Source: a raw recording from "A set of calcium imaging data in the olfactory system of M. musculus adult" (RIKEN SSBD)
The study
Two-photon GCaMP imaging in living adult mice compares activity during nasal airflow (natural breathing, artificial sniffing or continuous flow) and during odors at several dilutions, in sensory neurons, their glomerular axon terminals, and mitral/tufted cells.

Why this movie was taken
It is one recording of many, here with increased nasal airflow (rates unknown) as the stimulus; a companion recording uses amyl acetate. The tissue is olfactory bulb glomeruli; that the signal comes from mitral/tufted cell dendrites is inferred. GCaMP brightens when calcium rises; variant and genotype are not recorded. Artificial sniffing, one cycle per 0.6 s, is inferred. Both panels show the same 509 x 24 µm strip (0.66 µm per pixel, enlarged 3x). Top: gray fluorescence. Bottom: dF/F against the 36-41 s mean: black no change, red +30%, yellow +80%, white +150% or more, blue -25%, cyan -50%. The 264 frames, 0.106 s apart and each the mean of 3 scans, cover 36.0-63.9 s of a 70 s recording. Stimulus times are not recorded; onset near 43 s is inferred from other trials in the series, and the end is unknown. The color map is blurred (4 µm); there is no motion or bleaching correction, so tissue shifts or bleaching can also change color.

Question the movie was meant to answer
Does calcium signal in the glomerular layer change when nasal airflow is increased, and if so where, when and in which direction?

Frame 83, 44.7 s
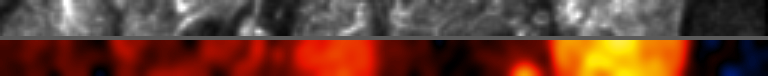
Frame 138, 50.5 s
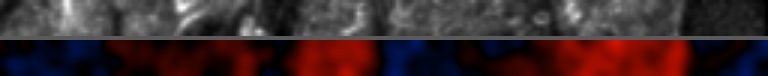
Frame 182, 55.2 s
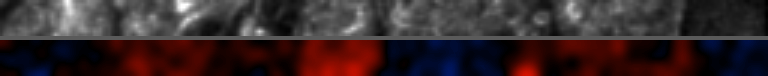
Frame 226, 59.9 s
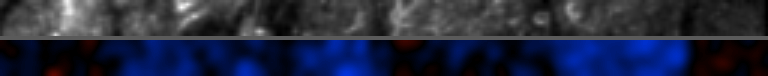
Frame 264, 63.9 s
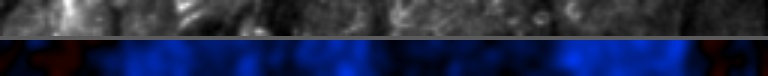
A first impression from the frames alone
Abrupt drop below rest that goes deeper than the resting sniff troughs. At about 56.0 s these three regions step together below the resting mean within about 0.3 s. They stay low for nearly 8 s, the strongest by about 12-18%. The resting swing was only 7-10% peak to trough, so the new level lies below the ordinary trough between sniffs. Losing the sniff-locked input alone would therefore not obviously explain it. Tonic sensory release may also have fallen, or inhibition may have been added, probably when the flow changed. The end of the stimulus is not recorded, and a sudden local focus change is not excluded.

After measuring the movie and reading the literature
Airflow-excited glomeruli sink below rest when stimulus ends
In one recording from a live mouse's smell centre, the spots that brightened during about 12 seconds of stronger nasal airflow dimmed below their resting level when the stimulus apparently ended, and stayed dim for at least 8 seconds although the sniff rhythm carried on; why is not known.

Glomeruli are the knots of the olfactory bulb where nose cells meet output neurons. Nose cells sense pressure as well as odor, so airflow alone can excite them. Here signal jumps at 43.5-43.6 s, sags, and from 55.6-55.7 s drops below its earlier level until the movie ends at 63.9 s.

What cannot be tested comes first: there is no flow log, no repeat and no reference dye, so neither the stimulus end nor the cause is known.

The drop is real. In each of the three named regions 11 of 11 later one-sniff means lie below every resting one, in both panels. Two details need correcting. The fall takes longer than 0.3 s (time constants 0.5 s in two regions, 1.2 s mid-strip), and only two of the three regions sink below their resting sniff troughs. Size is 9-14% by the color map and 15-27% by the gray panel. Sniff-locked input is not lost but continues in phase at reduced amplitude.

Averaging, blurring or excerpting could not make it: the 3-scan mean lasts 0.1 s, the blur is 4 µm, neighbours differ, and the same fall comes about 0.9 s earlier in the companion trial, whose stimulus began about 0.8 s earlier. Gray scaling does affect its size, and cutting at 63.9 s hides recovery. Lateral drift is under 0.06 pixel.

The amyl acetate companion helps and hurts. The strongest airflow glomerulus, unexcited by this odor, does not undershoot (0 of 11), and the excited left patch does (11 of 11). But of six excited regions only three undershoot clearly. The mid-strip glomerulus was excited (0.28), has strong sniff modulation and stays at rest. The ranking of undershoot with excitation, -0.90 in the airflow trial, is +0.29 here. So excitation alone does not set the undershoot.

A neural after-suppression remains the best reading (about 60%). The main rival is that flow settled below its starting rate (about 30%): sniff amplitude fell to about 0.7 of rest in most sniff-coupled regions, even one that did not drop, and airflow-sensitive glomeruli would then fall most. Adaptation of nose cells and lasting inhibition cannot be told apart.

The kind of event is known: mouse mitral/tufted glomeruli that respond to an odor are suppressed for seconds after it ends (PMC13066794). What may be new is the same after an airflow increase, in one trial. The likely source paper (Iwata et al. 2017) could not be read and may plot these traces. This is a solid observation of modest novelty.

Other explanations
1. Flow after the stimulus was lower than before it (about 30%). For: sniff amplitude falls to 0.66-0.75 of rest in A, A2, Mid, spot and even L, which does not drop, and to 0.42 in C; airflow-sensitive glomeruli would drop most. Against: the AA trial gives drops in A and A2 while Mid and C keep their sniff amplitude (1.12 and 0.95 of rest) and level. That shows undershoot can occur without a general flow loss, not that flow was unchanged in the airflow trial.
2. Local focus change or drift (about 3%). Against: shift under 0.06 source px, texture correlation 0.977-0.990, borders follow glomeruli, and C switches with the stimulus. Axial movement was not measured directly.
3. Bleaching (under 2%). Against: abrupt and selective; L does not drop.
4. Simple loss of sniff-locked input (under 3%). Against: rhythm persists in phase.
5. Inhibition newly added to unexcited glomeruli. Against: in the airflow trial the drop is deepest where excitation was largest.
6. Sensory adaptation versus lasting inhibition of the excited glomeruli: not separable here. The weak undershoot in non-sniffing N favors a withdrawn resting drive, but Mid in AA, which has such a drive and was excited, does not undershoot.

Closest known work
PMC13066794 (opened): the nearest. Two-photon imaging of mitral/tufted glomeruli in awake mice; after 5 s odors the ON responders are suppressed in the OFF period, an inverted pattern lasting seconds. Same: tissue, suppression of responders at offset, persistence. Different: odor, not airflow; passages read do not treat resting sniff modulation. What is left as new: the same kind of drop after an airflow increase, in one trial.
PMC8474650 (opened): two-photon output glomeruli; most return to baseline at odor end, 62/500 have complex dynamics including off responses and suppression.
PMC8059884 (opened): suppressed mitral/tufted calcium often comes with glutamate below baseline, attributed to lower excitatory drive, including sensory adaptation. During odor.
PMC4585128 (opened): habituation after 30 s odor reflects reduced peripheral input; measures later responses, not resting level.
PMC13116878 (opened): resting glomerular calcium depends on nasal airflow; nostril plugging lowers it over tens of minutes.
PMC3027679 (opened): nasal flow changes mitral/tufted activity in rats; no after-suppression in passages read.
PMC7378796 and PMC8275716, both opened: sniff-locking and odor signals; no undershoot after airflow in passages read.

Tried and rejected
Fixed-time or spliced-frame step: rejected, the fall moves with onset. Drift: rejected on shift and texture. Bleaching: rejected by selectivity. Loss of sniffing: rejected by phase continuity. "Undershoot depends on prior excitation" and "on excitation times resting sniff drive": both hold in the airflow trial and fail in the AA trial. My first draft called Mid little-responding in AA; a check shows a peak of 0.28, so Mid is a counterexample and not a control. Fits for N in air (edge of search range) and for C and Mid in AA (no step) are not used for timing.

